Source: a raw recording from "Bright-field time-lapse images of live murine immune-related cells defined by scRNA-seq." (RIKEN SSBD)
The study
The depositors filmed single live mouse cells in bright field, then isolated each with an automated cell picker and assigned its type by single-cell RNA sequencing. One set covers three cell lines (T cell, leukemia, hematopoietic progenitor); the other covers primary peripheral blood mononuclear cells (CD4+ T, CD8+ T and B cells).

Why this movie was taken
It is one of many recordings in the primary blood set, collected so that each cell's images are paired with a sequencing-defined type; it was not chosen for a particular event. The cell is a primary CD8+ T cell. No treatment, stimulus or control is recorded; medium, temperature and substrate are unknown. Imaging was greyscale transmitted light, Nikon Ti2-E, 20x objective, one focal plane; brightness is optical contrast and depends on focus, not a reporter. There are 30 frames, 1 min apart, 0 to 29 min. The field is a 32 x 32 µm crop, enlarged 4x (bicubic) to 0.08 µm per pixel from 0.32 µm, so enlargement adds no detail. Contrast is fixed; no frames were dropped or averaged. The crop appears re-centred on the cell in each frame (inferred), so travel cannot be read.
Question for the movie: what do the cell's outline, size, internal texture and optical contrast look like over 29 min, and do any of them change?

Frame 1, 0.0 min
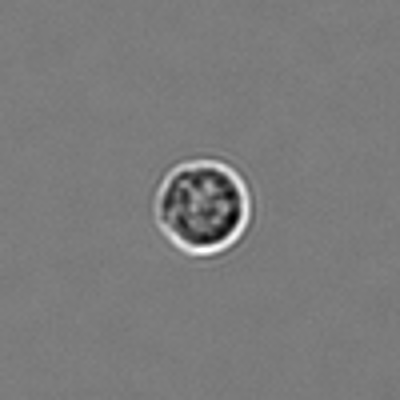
This is a single mouse CD8+ T cell from blood, the lineage that, once activated, kills infected or tumour cells. Between antigen encounters, such lymphocytes are typically small and metabolically quiet: a nucleus full of compact chromatin fills most of the cell, wrapped in a thin shell of cytoplasm with a few mitochondria, and a contractile actin cortex under the membrane keeps the cell round. When chemokine, adhesion or receptor signals arrive, that cortex is remodelled and the cell polarises, with a leading edge and a trailing uropod. With no stimulus recorded, the movie asks how far the cell's shape and interior vary on their own over half an hour.

At the start the cell is compact and nearly round, about 7.5 µm across including its bright refractile rim, which fits a small, unactivated lymphocyte, though size alone cannot prove that state. The smooth, unbroken edge suggests an intact membrane, and there are no blebs or long protrusions. One flank is slightly flattened and ends in a blunt corner where the rim is weaker, perhaps a small cortical ruffle or local cytoplasmic bulge. The mottled interior probably combines clumped chromatin with overlying organelles, which unlabelled optics at this resolution cannot separate.

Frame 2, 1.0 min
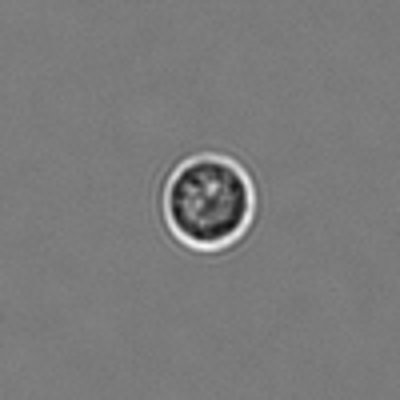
The cell has smoothed out the one irregularity in its outline within a minute: the flattened flank now bulges outward, and its blunt corner is gone, leaving a nearly even rim all round. Its size is about the same, so it shows no clear swelling or shrinkage. If the corner was a small ruffle or bulge, cortical tension from actin and myosin probably drew it back in; in other lymphocytes such folds come and go in seconds to minutes. A loosely attached cell could also have rolled, turning the corner out of profile.

The interior fits either reading. The mottling has rearranged, with a bright patch near the middle and a more continuous dark border beneath the rim. Organelles shifting around the nucleus, rotation of the whole cell or a small focus change could each do this, and chromatin reorganisation need not be involved. With no leading edge or uropod, the cell shows no sign of polarising.

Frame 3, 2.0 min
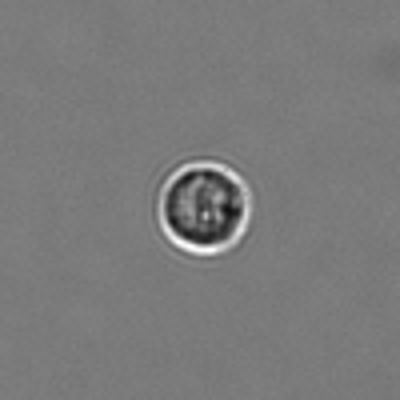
The cell stays round and about 7.5 µm across, but its smooth edge did not last. On one flank the rim has thinned and dimmed, with a small pale patch just inside it beside a dense dark spot. This could be a shallow membrane fold or a pocket of cytoplasm pressed against a locally remodelled actin cortex. The bright rim still closes around the cell, so nothing suggests rupture, and no protrusion extends outward.

The interior has been redrawn again: a broad pale region now lies beside a darker central band, with a compact bright spot near the middle. Because the pattern changes across the whole cell while the outline barely does, rolling of a loosely held cell is a strong candidate, and it could also bring the weak-rimmed flank into profile. Organelle movement or a slight focus shift remains possible. The dark band might be a nuclear indentation, common in lymphocytes, but that is a guess. The cell still has no front or rear.

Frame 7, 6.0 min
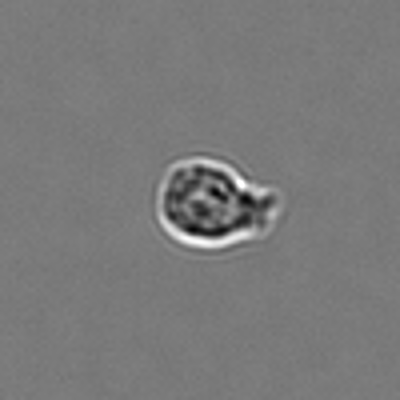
The T cell has broken its symmetry, and quickly: it stays nearly round through 5 min, then within a minute pushes out an irregular, forked protrusion about 3 µm long, stretching the whole cell to about 10 µm. The protrusion's faint rim and uneven tip suggest a thin, ruffling sheet, probably driven by actin polymerising under the membrane; a pressure-driven bleb would usually be smooth and rounded. The flank it grew from already had a patchy rim at 5 min, perhaps where the cortex was loosening.

The cell body tapers into the protrusion, as if cytoplasm is being drawn or squeezed toward it by cortical contraction. This could be a new leading edge, but a uropod is possible because travel cannot be read. The ring-like internal pattern at 5 min is distorted by 6 min, so the contents are deforming with the cell. Rolling alone can no longer explain the changes: the cell is actively remodelling, though the trigger, perhaps contact with the substrate, is unknown.

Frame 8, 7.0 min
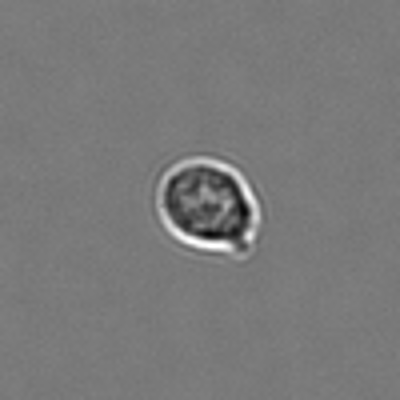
The T cell has pulled most of its protrusion back within a minute. The forked extension is gone, and the body has rounded into a blunt teardrop with a nub only about 1 µm long. Probably the actin in the sheet disassembled while myosin-driven cortical tension drew membrane and cytoplasm back into the body. A lifetime this short argues against stable polarisation; the cell seems to be probing, extending and withdrawing without committing to a front or a uropod.

The nub sits roughly an eighth of a turn around the edge from where the protrusion was. It could be the shrunken remnant, carried round as the cell rolled or swept sideways, or a new, smaller outgrowth; one-minute sampling cannot decide. The rim is weak only at the nub, so the cortex there is probably still being remodelled, while the rest of the edge is smooth and intact. The short dark bar inside has disappeared and the centre is paler, consistent with contents relaxing or rotating, or with a slight focus change.

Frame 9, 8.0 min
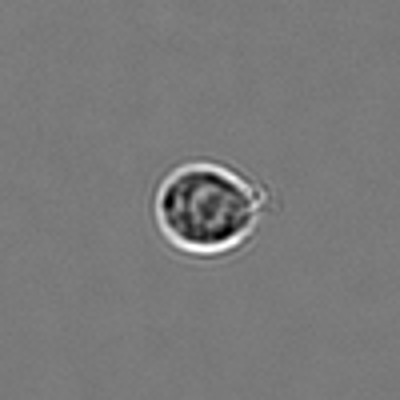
The T cell keeps a single pointed end, but that end now sits about a sixth of a turn further around the edge. The body still tapers into a nub about 1 µm long, which has narrowed into a bead-like tip behind a pinched neck, while the opposite side stays smooth and round. One taper lasting through both frames softens my last note: the large protrusion was brief, yet some asymmetry has outlived it.

The cell may have pivoted, perhaps around a small adhesion at the nub, or myosin may have drawn one nub in while actin pushed out another. The interior does not settle this: a pale arc around a darker centre and a dense spot opposite the nub have appeared, rather than the old pattern simply turning. The narrow neck could suit a uropod or a retracting remnant. Faint wisps beyond the tip may be fine membrane extensions, though diffraction could mimic them.

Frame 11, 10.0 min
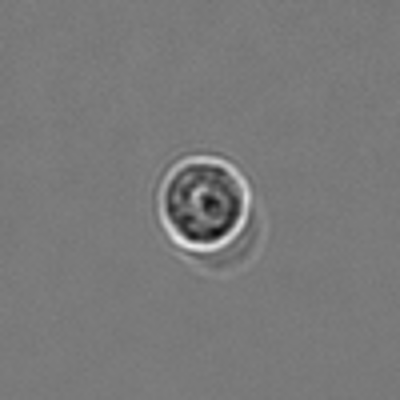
The T cell has lost its narrow nub and rounded up, so the asymmetry that began at 6 min has ended. By 9 min the body is round again, but the edge about a quarter turn from the nub is thick, uneven and strongly refractile, perhaps membrane folding as the protrusion's slack surface is gathered in. By 10 min that edge is smooth, so cortical tension has probably evened out.

A faint crescent now reaches about 2 µm beyond one side, but it is probably not a protrusion. It follows the arc of a circle as large as the whole cell and has only about a sixth of the total contrast, and the camera grain is weaker on that side of the field. This is what two overlapping image tiles would give if they were blended, as is standard when a mosaic is joined (PMC5504007), and the cell lay in a slightly different place in each. The mosaic is inferred. A thin lamellipodium could look alike in one frame, but would not quieten the empty background.

The interior again rearranges, with a pale arc hugging a dark central spot, which fits rolling.

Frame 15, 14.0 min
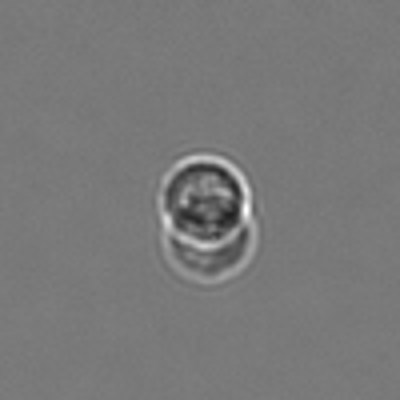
The T cell stays a round, closed body of unchanged size from 11 to 14 min, with no sign that it is inflating a bleb. What looks like a lobe on one flank is best read as a second exposure of the same cell: it is part of a disc as wide as the body, with its own rim and faint mottling, while the body dims as this copy strengthens. The copy supplies about a quarter of the total contrast at 11 min and about a third by 13 to 14 min, and the background grain weakens in step. A bleb would draw on the cell's own volume and would not change the empty medium.

The two positions lie 1.4 to 1.8 µm apart at 11 to 13 min and 2.7 µm at 14 min, and the copy moves about a sixth of a turn around the body, from one flank to the next. That probably reports how far, and in which direction, a loosely held cell moved between exposures, although imperfect joining of the tiles may contribute. Both exposures show a smooth edge, so the cell has neither front nor uropod in this interval. Interior texture cannot be read where the exposures overlap.

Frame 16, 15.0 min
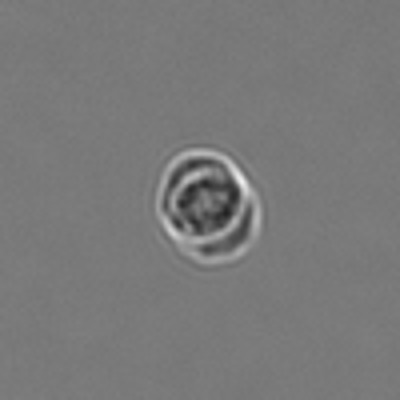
The T cell remains round and intact, recorded in two nearly equal exposures that now lie closer together. The pale arc through the body and the outer edge beyond it form one closed disc about 7 µm across, the same size as the body, so the drop in the lobe's reach since 14 min is a smaller separation, about 1.9 µm instead of 2.7 µm, and not cytoplasm being pulled back. Nothing here reports a bleb regaining its actin cortex.

The two discs carry similar contrast, each weaker than the single cell was earlier. Two stacked cells should instead add their contrast, so one cell in two blended exposures fits better. The cell probably shifted by a fraction of its width between the two, as a loosely held lymphocyte drifting or rolling would. The mottled interior is the sum of two patterns, so its apparent rearrangement says little about the nucleus or organelles. Both outlines are smooth and closed, with no protrusion, polarity or sign of rupture.

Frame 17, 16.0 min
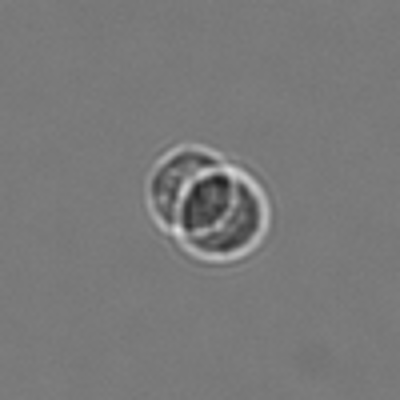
The T cell appears twice, as two round outlines of equal size about 3 µm apart, but it is probably still one cell. The exposed parts are each much weaker than the cell was before 10 min, and the shared lens is no darker than that single cell, whereas two stacked lymphocytes should give full-strength discs and an even stronger overlap. The empty background is also at its smoothest, as averaging two exposures would make it. There is thus no good evidence for a second lymphocyte, nor for division.

The copy that was the weaker one through 14 min is now the stronger, which is expected as the cell moves out of one tile's territory into the next. The cell is therefore probably travelling across the dish, and because it stays round with no front or uropod, drift or rolling is likelier than crawling. Each outline has a closed rim and mottled contents, so the membrane looks intact. Blebs and sheets are not needed to explain this frame.

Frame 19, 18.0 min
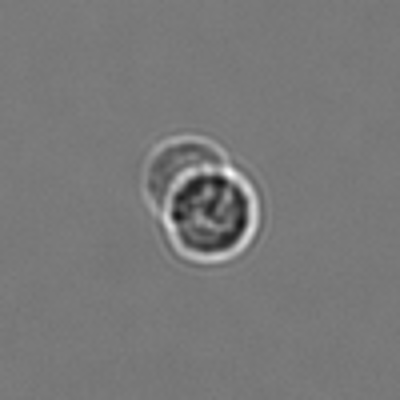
The T cell keeps a compact, round body through 17 and 18 min, and the paler lobe beside it is probably the fading exposure of the same cell. The lobe fits a disc as wide as the body, displaced by about 2.5 µm at 17 min and 3 µm at 18 min, and its share of the contrast drops from about two fifths at 16 min to under a third while the body's rim strengthens. The lobe's paleness is therefore a matter of weighting, not of dilute cytoplasm or a leaking cell, and the body's darker, coarser interior need not mean that its contents have condensed.

At 17 min the fading outline has a thin, ragged rim that is smooth again by 18 min. Fine membrane folds or short projections at the moment of that exposure could cause it, as could a focus difference, but the stronger exposure shows a smooth edge in the same minute, so any such change was small or very brief. The body keeps its width and closed rim, with no lysis and no settled polarity.

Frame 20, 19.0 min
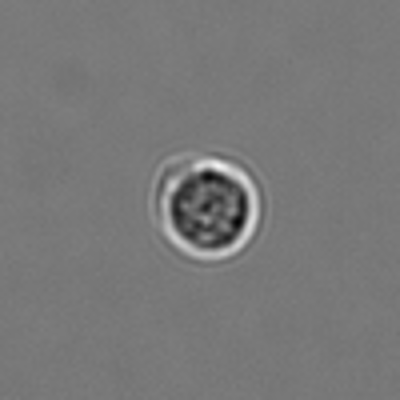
The T cell is round, smooth-edged and strongly refractile, and the pale lobe's shrinkage is probably not a retraction. The faint crescent still fits the edge of a cell-sized disc, now only about 1.6 µm from the body instead of 3 µm, and with about a fifth of the total contrast. The two exposures have simply caught the cell in closer positions, while the older one continues to fade. No return of cytoplasm to the body needs to be invoked, which agrees with the body being no wider.

The finer, more even mottling inside the body is easier to trust than in the previous few minutes, because one exposure now dominates, but some of the change comes from losing the second pattern. The crescent's slight angularity might reflect a shallow fold in the older exposure. The rim is continuous around most of the edge and weaker only where the copy crosses it. The cell shows no front or uropod, and nothing suggests lysis.

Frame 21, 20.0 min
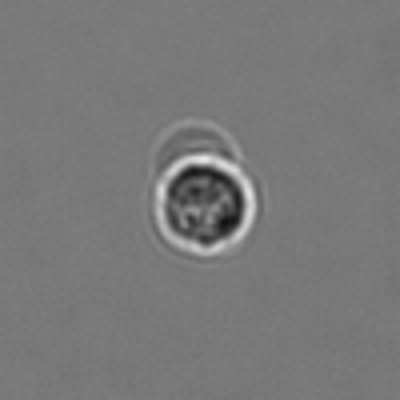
The T cell makes one small local change at its own edge: a point has appeared on the flank opposite the pale dome, where the dark interior and bright rim both come to a blunt tip. It belongs to the stronger exposure, so it is probably real, perhaps a cortical pucker or a short tether to the substrate.

The dome itself is probably not a renewed bleb. It again fits a disc as wide as the cell, displaced by about 3 µm and carrying about a fifth of the contrast, so it is the older exposure fading out with the cell once more caught further apart. Its near-transparent interior reflects that low weight, not thin cytoplasm. The apparent retraction and refilling between 18 and 20 min would then be changes in the distance between two exposures.

The body's rim closes all round. It looks slightly broader and dimmer than a minute earlier, by a few per cent in diameter, which a focus shift could produce, so swelling is not shown. There is no sign of lysis.

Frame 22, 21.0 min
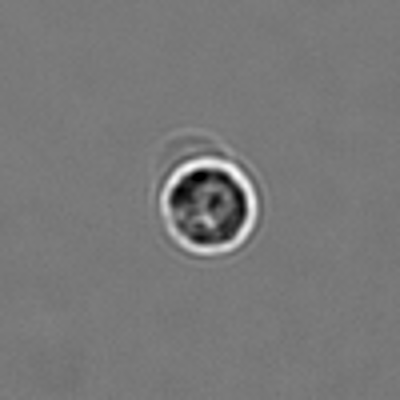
The T cell rounds up cleanly, and the small point seen at 20 min has gone within a minute, so it was probably a brief cortical pucker and not a lasting tether. The body is now almost circular, about 7.7 µm across including its rim, with a brighter rim and a darker interior. Part of that gain in contrast is expected, because this exposure now supplies about nine tenths of the picture, but the rim is also stronger than in the first minutes, so a small focus shift or a taller, more tightly rounded cell may contribute.

The pale arc beyond the body continues to fade to about a tenth of the total contrast and still matches a cell-sized outline. It is better read as the last trace of the older exposure than as a bleb being squeezed back. Dense patches just inside one flank are probably chromatin or organelles brought into view as the cell turns. The closed rim shows no rupture, and there is no front or uropod.

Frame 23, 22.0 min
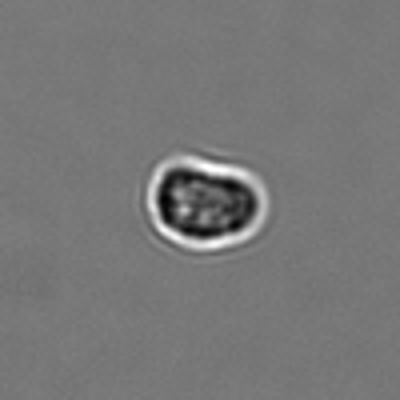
The T cell now deforms its whole dense body. Within a minute the circle, about 7.7 µm across, becomes a bean almost 10 µm long and a little over 7 µm wide, with a shallow dent in one long side. Mottled contents reach both ends, so the bulk of the cell, probably including its nucleus, has stretched. Uneven myosin contraction, strongest at the dent, could squeeze the contents lengthwise. The visible area grows by about a fifth, which the cell could supply by flattening somewhat and unfolding membrane ruffles, without gaining volume. A tilted cell shown in a new profile remains possible.

Only a trace of the older exposure is left, as a faint line beside the dent, so the bean is the shape of the cell itself and not a blend of two positions. One end is somewhat broader, but no sheet or uropod marks a front or rear. Division is unlikely: the dent is one-sided and nothing earlier resembled mitosis. The continuous rim shows no sign of rupture, and such fast remodelling argues against passive collapse of a failing cell, though stress is not excluded.

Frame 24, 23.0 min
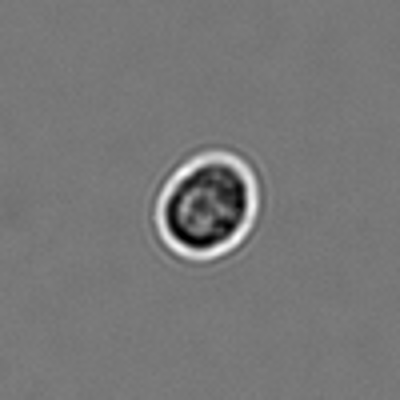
The T cell is rounding up again: within a minute the bean relaxes into a broad oval, about 9 µm long and 7.5 µm wide, and the dent softens to a slightly flattened, bright-rimmed flank. The uneven cortical contraction that probably pinched the body has eased, letting tension even out and push the contents back toward a sphere. The projected area hardly changes, so the cell has redistributed its volume rather than visibly swollen or shrunk.

The long axis has also turned by roughly a fifth of a turn, and the flattened flank lies about where that rotation would carry the dent. A loosely held cell turning while it rounds would explain this, although fresh contraction along another axis is possible. A pale ring around a darker centre now occupies one half of the interior; it could be the nuclear edge, but this is a guess.

A single outline is visible and the rim is continuous, so the cell still shows no front, uropod or sign of lysis.

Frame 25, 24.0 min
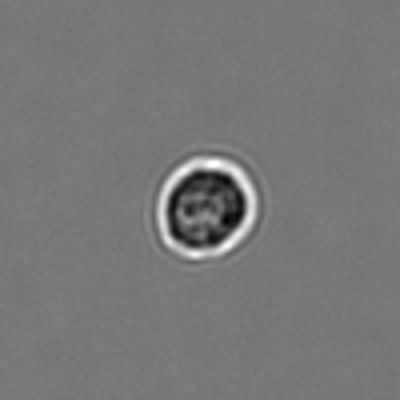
The T cell continues to round up but has not finished. Its oval body has shortened from about 9 µm to about 8.6 µm, with a width of about 7.7 µm, so it is still slightly longer than the almost circular shape at 21 min. Cortical tension, probably now more even around the cell, would pull it toward a sphere. Two minutes on, recovery is still incomplete, so it is slower than the deformation, which took no more than a minute. The visible area has fallen by a few per cent, too little to show volume loss.

The edge is not perfectly smooth: shallow facets meet at blunt corners, and the rim brightens in short stretches. Small membrane folds or patches of uneven cortical tension could do this as the stretched surface is taken up.

The pale ring has broken into mottled patches with two small dark spots, which weakens my suggestion that it marked the nuclear edge, though rotation or a focus shift could hide a real boundary. The rim remains closed, with no new protrusion.

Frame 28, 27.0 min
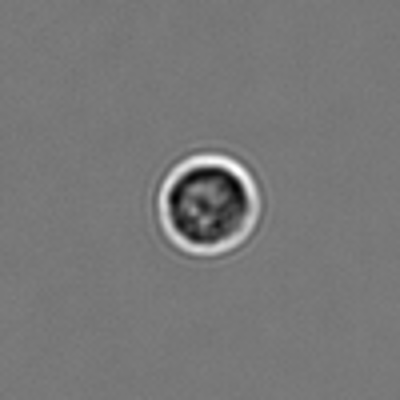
The T cell has completed its rounding and then held that shape. At 25 min its edge still has shallow facets and blunt corners; by 26 min it is a smooth, nearly perfect circle about 8 µm across, and it stays close to that at 27 min. Cortical tension is now probably even around the cell, with the slack membrane folded too finely to resolve. No nub or dent has returned since the bean relaxed, so the remodelling has at least paused, with no lasting polarity.

The interior is still redrawn every minute while the outline holds steady, which favours rolling of a loosely held sphere or organelle movement over further deformation. On one flank at 27 min the rim and the dark border beneath it weaken. The background grain is falling again on that side, so a faint second exposure probably overlies the cell and may soften this edge; a local cortical change cannot be told from it. Measured at the same edge, the outline is only about 0.3 µm wider than at the start, with a brighter, thicker rim, so focus could account for it and swelling is not shown. Nothing suggests lysis.

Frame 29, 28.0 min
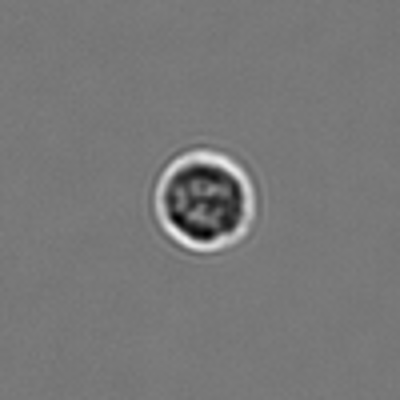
The T cell stays round and about 8 µm across, but its edge looks less uniform. On the flank where the rim and dark border had weakened at 27 min, the edge now carries a small blunt bump, well under 1 µm, beside a shallow notch where the bright rim presses inward. A second exposure of the cell, displaced by about 0.7 µm toward that flank and weighing about a fifth to a third of the total, could produce much of this, and the background grain has fallen further, as such blending would make it. A small membrane fold, where actin's hold on the membrane has loosened, could add to it, especially at the sharp notch, but one frame cannot separate the two. It is therefore weak evidence that the cortex is changing, and no sign of another protrusion.

The interior is rearranged again, with pale patches on either side of a darker central band, and the rim is dimmer overall. Blending would reduce contrast in this way, with rolling or a small focus shift as further contributors. The rim remains closed, with no sign of lysis or polarity.

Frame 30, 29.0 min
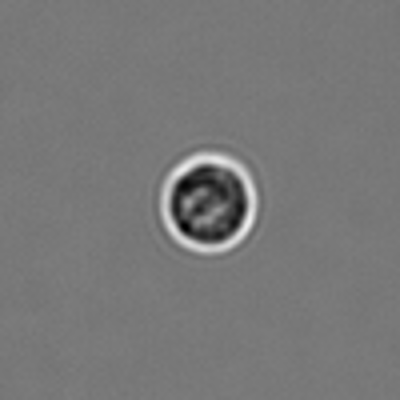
The T cell's outline is smooth again within a minute, so whatever shaped the bump and notch at 28 min did not grow into another protrusion. Cortical tension may have drawn a small fold back in, but if part of the irregularity came from a displaced second exposure, the two exposures need only lie closer together now. A slight flattening, with a thicker bright rim, lies on nearly the opposite flank, perhaps a new shallow fold. The interior has again rearranged, with pale patches around a dark spot, though blended exposures make its texture hard to read. The cell stays about 8 µm across.

The recording therefore ends with a compact, nearly round cell after two real episodes of shape change: a protrusion and nub at 6 to 8 min, with an uneven edge at 9 min, and whole-body bending at 22 min that rounded up by 26 min. That reversibility and the closed rim suggest a working contractile cortex and argue against progressive lysis, but do not prove viability or show activation. No front or uropod lasts. What triggered either episode remains unresolved.

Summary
A blood CD8+ T cell keeps a large nucleus in a thin shell of cytoplasm. Its shape depends on the balance between actin-myosin tension, which rounds the cell, and actin growth or internal pressure, which pushes membrane outward. Here the cell began nearly round (0 to 5 min), then extended a forked protrusion about 3 µm long at 6 min, mostly withdrew it by 7 min, kept a narrow nub at 8 min and an uneven edge at 9 min. From 10 to 21 min the body stayed round. The pale crescent or lobe beside it in this interval is most probably a second exposure of the same cell, blended where two image tiles overlap: it is a disc of the cell's own size, its share of the contrast rises from about a sixth to nine tenths as the original outline fades, and the background grain falls and recovers in step. At 22 min the whole dense body bent into a bean almost 10 µm long. It rounded up by 26 min and stayed compact to 29 min, when a second blended interval makes a small bump at 28 min hard to interpret. No lasting front or uropod formed. The forces involved are inferred, since neither actin nor myosin was labelled, and the mosaic is inferred from the images.

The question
The movie answers this partly. Outline clearly changes: round at 0 min, forked at 6 min, tapered with a nub at 8 min, bean-shaped at 22 min and round again at 29 min; the lobed outline at 18 min is not counted. The round cell measures about 7.5 µm across, rim included, at first and nearly 8 µm at the end, a difference of about 0.3 µm that rim width and focus could explain, so real swelling is unproven and volume cannot be measured. Internal texture stays mottled while its pattern changes almost every minute; rolling, organelle movement and focus cannot be separated, and from about 10 to 21 min and 27 to 29 min two patterns may be summed. Optical contrast also varies: it drops in the blended frames, most at 15 to 17 min, and the rim is brighter and thicker after 21 min than at 0 min. Neither need mean a change in composition.

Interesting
1. The apparent bleb, sheet or second cell at 10 to 21 min is probably one T cell seen twice. I hold this with high confidence, because a real lobe would not change the noise of empty medium, and several other cells in the collection show the same doubled discs with changed noise, while one with a genuine pale lobe does not. Checking the unstitched tiles and their capture times would settle it. Such frames would mislead a classifier trained on cell shape.

2. The body bent into a bean at 22 min and recovered over about four minutes. Uneven cortical contraction may have squeezed the contents. I am confident of the shape change but not the cause, and a tilted view is possible. Three-dimensional imaging with a myosin reporter, with and without a myosin inhibitor, would test this.

3. The cell probably travelled. The blended zone passes it at roughly 6 to 8 µm per minute, yet the cell is round with no front, so drift or rolling seems likelier than crawling; confidence is moderate for the movement and low for the cause. Uncropped movies, with inert beads beside the cell, would separate flow from motility.

